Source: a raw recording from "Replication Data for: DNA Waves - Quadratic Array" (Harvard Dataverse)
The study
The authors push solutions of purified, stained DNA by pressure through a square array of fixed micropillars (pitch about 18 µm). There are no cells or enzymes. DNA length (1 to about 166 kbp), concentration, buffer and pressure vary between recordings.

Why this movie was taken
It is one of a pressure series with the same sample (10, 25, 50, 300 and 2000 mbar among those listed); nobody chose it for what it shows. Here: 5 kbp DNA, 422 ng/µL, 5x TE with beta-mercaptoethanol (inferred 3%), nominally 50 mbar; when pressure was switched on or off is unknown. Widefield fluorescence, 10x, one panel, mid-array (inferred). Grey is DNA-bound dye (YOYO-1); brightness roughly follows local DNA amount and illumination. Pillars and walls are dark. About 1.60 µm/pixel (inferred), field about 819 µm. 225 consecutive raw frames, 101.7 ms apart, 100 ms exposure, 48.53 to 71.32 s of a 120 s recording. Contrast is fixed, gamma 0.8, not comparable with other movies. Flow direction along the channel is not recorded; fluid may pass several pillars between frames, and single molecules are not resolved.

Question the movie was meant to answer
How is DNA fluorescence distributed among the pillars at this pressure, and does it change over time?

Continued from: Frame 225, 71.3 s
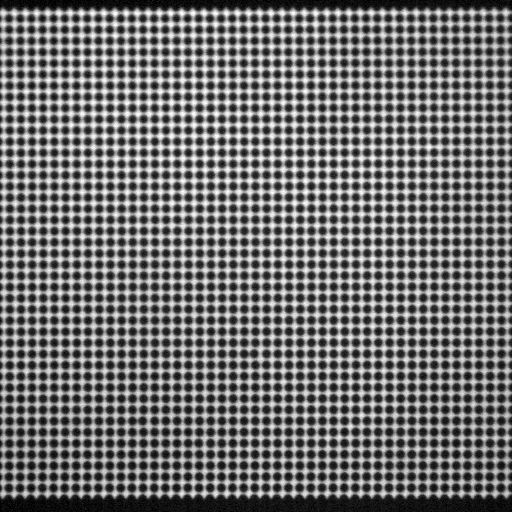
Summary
The system is a solution of stained 5 kbp DNA, close to the concentration where coils start to overlap, among rigid pillars. Its coils should be a few tenths of a micrometre across, far smaller than the gaps of about 4 µm (PMC10893274), and hardly entangled. Flow past pillars would stretch them, but chains this short should recoil within about 2–30 ms (my estimate). Elastic stress can build up only if coils are deformed again before they relax. In other work, longer DNA at high concentration forms waves of DNA concentration in such arrays (PMC10603618).

Here the solution was flowing, but slowly. A faint mottling of the YOYO-1 signal, about a quarter of a percent, moved one way along the lanes at a steady 20–30 µm/s from 48.5 to 71.3 s, while the pockets between successive pillars were nearly still. A coil therefore took more than half a second to pass each pillar, many times its expected recoil time. DNA was almost evenly distributed and stayed so at 56.4, 62.5, 68.3 and 71.3 s, without waves, sharp bands or strongly depleted zones. Slow flow and quick recoil, together with repulsion between like-charged chains, probably explain this, although stretching itself was not visible.

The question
At nominally 50 mbar, DNA fluorescence is nearly uniform from pore to pore, and its distribution changes very little from 48.5 to 71.3 s. The pattern of bright pores and dimmer gaps is geometry and blur. The gentle dimming toward one wall is probably only partly illumination: across recordings of this array the profile along the lanes is the same within about 1%, but the wall-to-wall profile differs by several percent, so steady sideways differences in DNA concentration are likely. The one change over time is slow and tiny: the middle lanes gained about 0.3% relative to lanes nearer both walls. The movie answers clearly for strong, broad redistribution, which would have stood out: at 300 mbar some lanes change by 2% in a similar time. It answers only partly overall, because faster, finer or vertical variations could be hidden.

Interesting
1. The faint mottling acts as a natural flow tracer. It probably comes from random crowding of coils, and its speed does not follow nominal pressure: roughly 100 µm/s at 10 mbar and 4 µm/s at 25 mbar. I am confident of the motion here, less so of its source. Add tracer beads and log the pressure, so that each recording can be ranked by measured speed.

2. The sideways DNA profile differs between recordings and drifts slowly here. Similar stripes in other work were attributed to sample concentration fluctuations and focusing in the inlet channels (PMC10893274). Confidence is moderate. Image the inlet and the array together, and flat-field with free dye.

3. One pillar in the half nearer the dimmer wall stands nearly 2 µm out of line along its lane, narrowing one gap and widening the other, and DNA does not collect there. Both gaps lie in sheltered fluid between successive pillars, so this tests snagging only weakly. Compare the same site with longer DNA.

4. YOYO-1 signal shows no loss over 22.8 s and rises by about 0.5%. About a third of the field was never refilled, so bleaching must be slow; the rise could be lamp drift or richer inflow. Compare with pressure off.

